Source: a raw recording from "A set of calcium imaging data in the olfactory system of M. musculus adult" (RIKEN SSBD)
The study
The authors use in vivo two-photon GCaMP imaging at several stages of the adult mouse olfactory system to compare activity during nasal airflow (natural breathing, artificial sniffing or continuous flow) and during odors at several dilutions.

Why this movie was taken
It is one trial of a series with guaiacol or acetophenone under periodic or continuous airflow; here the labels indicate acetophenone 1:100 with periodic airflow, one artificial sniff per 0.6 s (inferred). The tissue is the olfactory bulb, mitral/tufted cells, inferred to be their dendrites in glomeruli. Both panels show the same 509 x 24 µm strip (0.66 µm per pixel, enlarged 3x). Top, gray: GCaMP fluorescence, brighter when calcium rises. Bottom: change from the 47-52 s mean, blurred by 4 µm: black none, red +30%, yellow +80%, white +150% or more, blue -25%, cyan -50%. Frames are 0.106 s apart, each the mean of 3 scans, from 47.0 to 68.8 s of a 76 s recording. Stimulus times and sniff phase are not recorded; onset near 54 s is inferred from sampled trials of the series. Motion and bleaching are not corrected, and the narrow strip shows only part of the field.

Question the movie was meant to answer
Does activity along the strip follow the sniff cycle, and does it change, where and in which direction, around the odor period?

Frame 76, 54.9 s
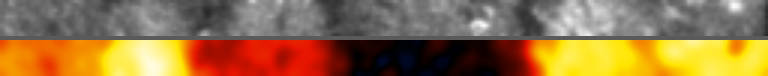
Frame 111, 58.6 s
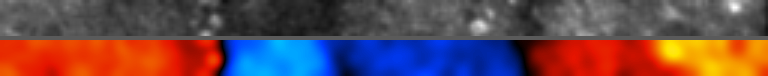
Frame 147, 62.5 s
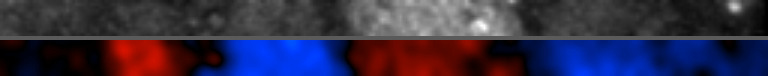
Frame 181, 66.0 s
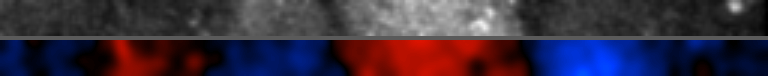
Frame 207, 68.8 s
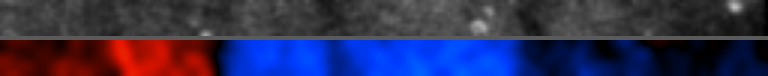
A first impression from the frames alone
The sensitive glomerulus jumps by about half a sniff when the odor response ends. The notes report that its rhythm persists, but not that its timing changes. In the kymograph its peaks during odor are about 0.60 s apart up to about 60.2 s. The next expected peak, near 60.8 s, is instead a trough at baseline. Pulses resume near 61.1 s and continue about every 0.60 s, so the train is displaced by roughly 0.28 s. The sampled strips agree: during odor these tufts are high when the wider glomerulus is high (57.6, 59.4, 60.0 s). Afterwards they are highest while the wider one is low (67.5-68.8 s), in step with the opposite end. The persisting rhythm is therefore not just a shrunken odor response. A second, later drive may have been unmasked, such as mechanosensory or late-sniff input, or rebound after inhibition early in the sniff. The displacement is read by eye from the kymograph. The mechanism is a guess.

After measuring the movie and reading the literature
Glomeruli flip sniff timing when odor ends
In two of two trials, when acetophenone stopped, patches of mouse olfactory bulb resumed their airflow-locked calcium rhythm about half a sniff later than during the odor, while a neighbouring patch kept its timing; the cause is untested.

What is untested comes first: no sniff trace, sensory-input imaging or washout measure exists here, so the cause is inferred. All data are one strip, two trials.

Mitral and tufted dendrites in the mouse olfactory bulb follow clean airflow as well as odor. In this strip the wide glomerulus (W) and narrow glomerulus (N) pulse early and together, the left end (L) half a cycle later, and the sensitive glomerulus (S) is almost silent.

Acetophenone recruits S in step with W. The first reader saw S restart about half a sniff out of place when the odor response ends. That is right: S is in phase with W in 7/7 odor windows and near antiphase in 12/12 afterwards, in 2/2 trials (windows overlap slightly). One peak gap lasts 0.87 or 0.90 s in place of 0.6 s. W is only briefly delayed and L shifts 0.11 cycle, so the airflow cycle did not jump.

The reader missed N, the stronger case. Early in 11/11 windows before odor, it fades, then regrows at the opposite half of the cycle in 12/12 windows, in 2/2 trials. Three of seven regions (S, P, N) reverse between odor and post-odor; W does not, L and R1 return to their earlier late phase, and R2 is too weak. S had almost no rhythm before, so there a rhythm is gained rather than reversed.

Every pixel of S and N flips, without motion. L cannot be leaking in. Display gamma and frame subsampling change nothing; averaging three scans blurs all regions alike. The excerpt ends at 68.8 s, so recovery is not seen.

The reader's view that this is not a shrunken odor response is supported; the proposed late drive or rebound is plausible, not shown. Under continuous air after acetophenone N stays at 0.07-0.09, under pulsed air it recovers to 0.21-0.29. During guaiacol pulses, which slightly lower its mean, N also pulses away from W. I infer that lost or suppressed early drive leaves late firing. Against this, S never falls below its pre-odor level, its rhythm decays, and N drifts and weakens. Residual dilute odor fits the raised S after acetophenone and remains the main rival; it explains N less well.

The likely source paper could not be read and may plot these traces. The nearest opened work reports persistent inverted OFF responses in bulb glomeruli (PMC13066794), without sniff phase in the passages read. What is left as new is inversion of phase within the sniff. Deciding test: image sensory terminals and glutamate with a flow trace, measured washout and a second odor.

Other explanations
1. Residual dilute acetophenone with longer latency, 25%. For: S stays raised after acetophenone in continuous air (0.077-0.081 to 0.10-0.12) but not from 64 s after guaiacol (0.067 to 0.063-0.066); lower concentration delays mitral/tufted responses (PMC4672005). Against: S phase holds at 0.55-0.57 while its amplitude falls by about a third; N, suppressed just after the odor, flips too. Washout not measured, so not excluded.
2. Switch between cell populations sharing the neuropil (early tufted, late mitral dendrites), 18%. For: tufted and mitral cells lock to different sniff phases without odor (PMC7378796). Against: all S and N pixels flip, but single dendrites are not resolved.
3. Change of airflow cycle or valve timing at odor offset, 4%. Against: no half-cycle shift in W or L. For: both do show a small transient or shift.
4. Bleed, motion, averaging or display artefact, 3%. Against: checks.

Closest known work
Nearest opened: PMC13066794 (passages): mouse bulb glomeruli show OFF responses anticorrelated with ON that persist after odor. Same: seconds-long inverted state after offset. Differs: response amplitude; passages read do not treat sniff phase. Left as new: the inversion is of phase within the sniff cycle.
PMC7378796 (passages): mitral and tufted sniff-locking diverges without odor, and odor shifts phase. Differs: no post-odor flip in passages read.
PMC5179112 (passages): sensory-evoked firing gated outside the respiratory firing phase, shifting activity across the cycle. Differs: optogenetic input, no post-odor state.
PMC4672005 (passages): latency lengthens at low concentration (rival 1).
PMC8059884 (passages): suppressed calcium usually mirrors suppressed glutamate; favours an input-side cause.
PMC3610170 (passages): apparent offset responses from sniff bursts; here airflow is artificial (inferred).
PMC3027679 (passages): airflow alone drives synchronised mitral/tufted firing in some cells.
PMC12506969 (passages): bulb processes airflow; cites phase coding.
PMC8369031 (passages): review; adaptation and evolving mitral/tufted responses.
Not opened: Iwata 2017; Patterson 2013 PNAS (odor afterimage).

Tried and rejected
- Half-cycle jump in L or W: none, but W delays transiently and L shifts 0.11.
- Gradual slide: S slides only about 0.04-0.07 cycle over the odor, then jumps. The 59.9-60.9 s windows straddle the change.
- Bleed, motion, saturation, duplicate frames: rejected.
- Gamma and frame subsampling: phases change by at most 0.01. Means and percentages do depend on gamma and the unsubtracted offset.
- Averaging: 3 scans per 0.106 s frame, about 5.65 frames per cycle; blurs peaks but acts equally on W, L and S. Raw 28 Hz scans not available.
- Excerpt: ends at 68.8 of 76 s, so recovery is not seen. Trial 67 and the main trial both start at the same normal N phase (+0.09), so if they were run in succession the state recovers between them (order not recorded).
- Went against or limits: R2 and W do not reverse; L and R1 only return; S pre-odor rhythm weak; N late phase drifts.

